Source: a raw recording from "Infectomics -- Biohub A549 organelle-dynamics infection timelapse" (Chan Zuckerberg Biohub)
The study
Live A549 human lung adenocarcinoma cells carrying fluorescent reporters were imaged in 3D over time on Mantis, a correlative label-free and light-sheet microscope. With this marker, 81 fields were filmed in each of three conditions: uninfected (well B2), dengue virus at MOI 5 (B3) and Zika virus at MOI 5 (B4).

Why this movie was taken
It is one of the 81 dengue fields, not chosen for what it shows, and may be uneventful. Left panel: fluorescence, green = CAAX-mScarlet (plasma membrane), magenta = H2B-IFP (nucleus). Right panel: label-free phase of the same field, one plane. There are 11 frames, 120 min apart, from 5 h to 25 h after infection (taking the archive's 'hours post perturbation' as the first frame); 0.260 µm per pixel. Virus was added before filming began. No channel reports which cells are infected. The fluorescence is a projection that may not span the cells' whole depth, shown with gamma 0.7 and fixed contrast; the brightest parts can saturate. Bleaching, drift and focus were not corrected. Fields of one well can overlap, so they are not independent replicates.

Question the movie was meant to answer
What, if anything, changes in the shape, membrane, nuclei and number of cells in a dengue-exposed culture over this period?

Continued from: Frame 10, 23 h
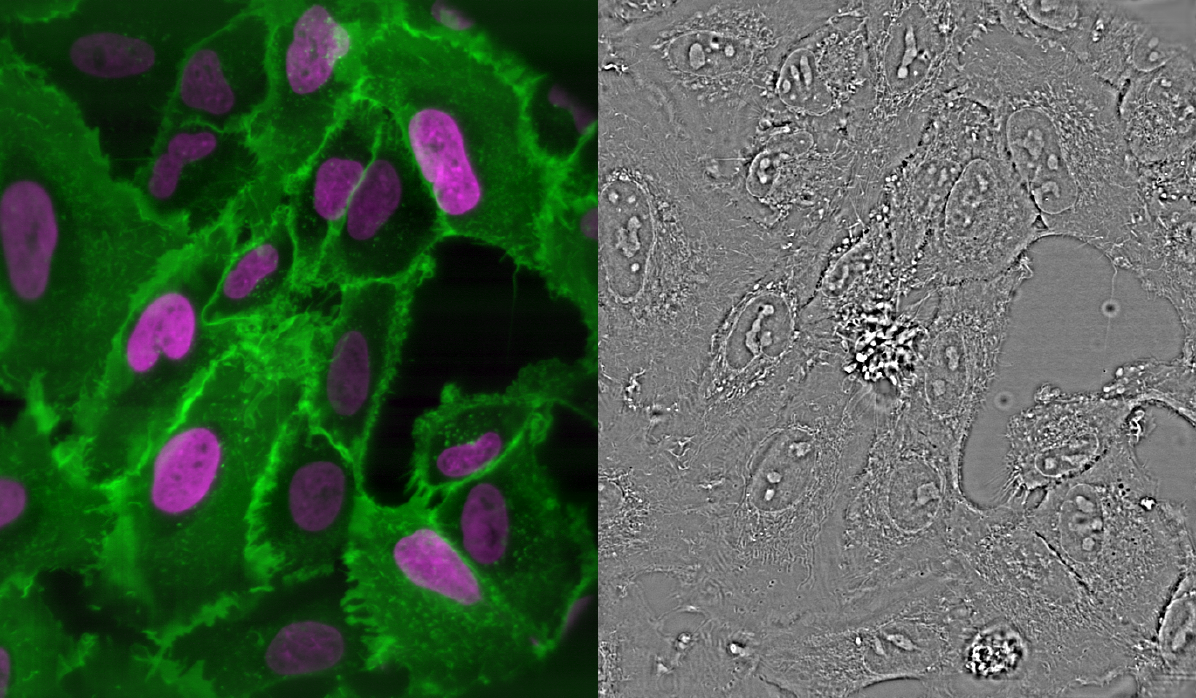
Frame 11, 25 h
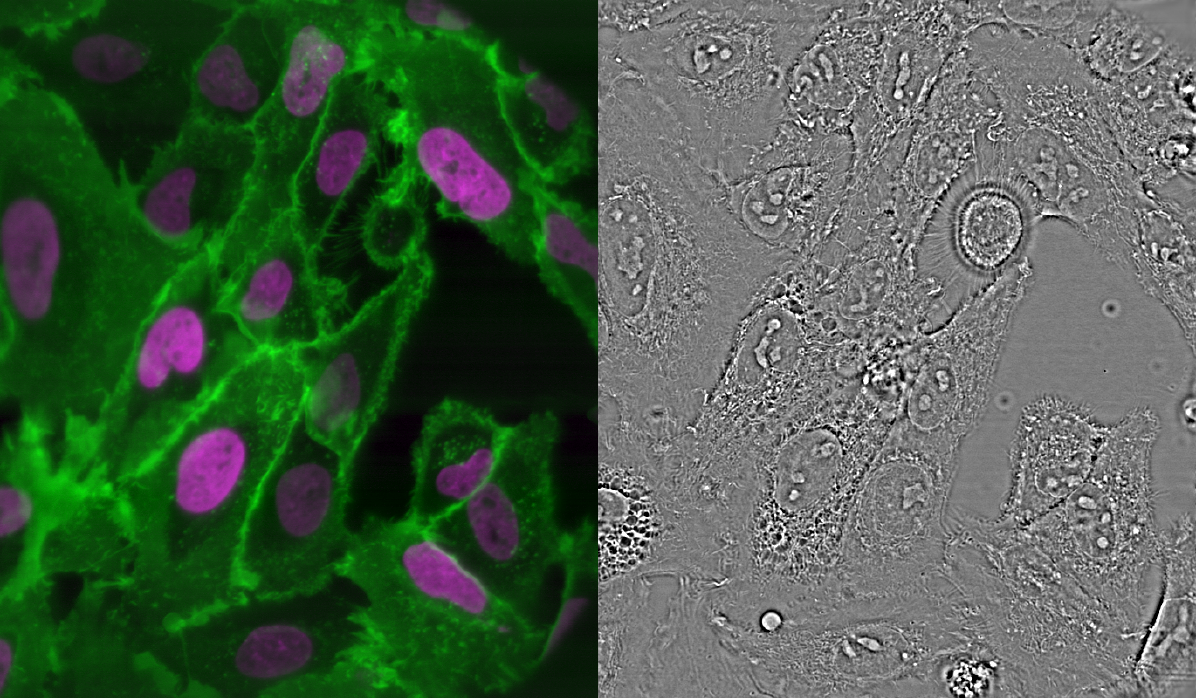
Several sheet cells have abruptly filled with vacuoles, the clearest late change in this culture. The large lower cell has foamy vacuoles around its nucleus, its cleft-nucleus neighbour has a milder patch, and a thick cell at the left edge is packed with them, some about 2 µm wide; none was foamy at 23 h. The vacuole centres are dark in phase while nucleoli in the same plane are bright, so they are probably watery compartments, such as swollen ER, endosomes or macropinosomes, and less likely dense lipid droplets. DENV expands the ER (PMC9640912), and the related Zika virus can cause ER-derived vacuoles (PMC6971992), so infection is plausible. Two other dengue fields show similar cells at this stage and three uninfected fields show none, but stress confined to this well could do the same.

Another cell has rounded up, probably for mitosis. At 23 h it was the member of the closely paired cells nearest the hole, with a flat interphase nucleus; now it is circular and anchored by radiating retraction fibres, like the 21 h cell that divided. Its H2B is almost undetectable, but rounded uninfected cells can also lose theirs from the projection and then yield daughters, so this does not itself suggest death.

The trio's bright nucleus has not returned and no daughters have appeared, which strengthens the case for cell loss. The globules have shrunk and the tangled CAAX folds have become narrow contacts, as neighbours close over the site. The compact cell across the hole has re-spread, and most of the sheet remains intact.

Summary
The A549 cells behaved as a motile epithelial sheet: protrusion, contraction and changing contacts rearranged it, while division and migration added cells. From 5 to 15 h, cells spread over bare substrate, closed internal gaps and gathered across the main gap. CAAX-mScarlet showed ruffles turning into narrow contacts, probably through actin-driven spreading and adhesion. Several compact cells later re-spread, so their contraction was reversible. By 19–21 h the two sides had met and narrowed the gap to a slot, which retraction reopened by 23 h.

Divisions were probable at 17 h and almost certain at 19 h. A cell that rounded at 21 h had two daughters by 23 h; another rounded at 25 h, probably for mitosis, with unresolved fate. The trio's H2B-bright cell was probably lost between 21 and 23 h, and neighbours covered its site by 25 h. Between 23 and 25 h two cells became strongly vacuolated and a third mildly so.

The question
Partly answered. Cell shape and membrane contacts changed continually and mostly reversibly (11, 15, 21 and 25 h). Visible nuclei, counting those cut by the field edge, rose from roughly 16 at 5 h to 22 at 25 h, through both division and migration into view, so this is not a proliferation rate. Most nuclei stayed in interphase with smooth or lobed outlines, and the sheet showed no widespread rounding, fragmentation or detachment. One probable death (23–25 h) and late vacuolation (25 h) are the only candidate injuries. Migration, lobed nuclei and divisions also occur in three uninfected fields, so they are not dengue effects by themselves. Vacuolated cells appear in two other dengue fields (23–25 h) and in none of those uninfected fields at 23–25 h, which makes vacuolation the best candidate. The comparison still rests on one well per condition, with no infection marker. Intact morphology does not show that cells were uninfected: in another A549 study at MOI 5, every sampled cell was infected at 28 h with no obvious change in form (PMC3966871).

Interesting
1. Foamy vacuoles filled cells abruptly between 23 and 25 h. Their centres are dark in phase while nucleoli are bright, which favours watery compartments such as swollen ER, endosomes or macropinosomes over lipid droplets. Infection or stress confined to this well could cause them. I am confident of the change, not its cause. Stain for dengue NS3 or double-stranded RNA, with ER and endosome markers, and score replicate wells blind.

2. Division evidence appeared here only from 17 h, but this is probably chance: uninfected fields had rounded cells at 11–13 h, and another dengue field had a dividing pair at 15 h and condensed mitotic chromatin at 17 h. Confidence that dengue delays division is low. Track divisions across independent wells, then stain for viral antigen to ask whether infected cells divide.

3. One nucleus kept its cleft through much of the movie (5, 11, 15, 21 and 25 h), with varying depth, whereas an upper dumbbell nucleus at 15 h became a nearly smooth oval by 25 h. The first may have a structural fold and the second passing compression; confidence is moderate. Lamin A/C imaging in full 3D, with and without myosin inhibition, would test this.

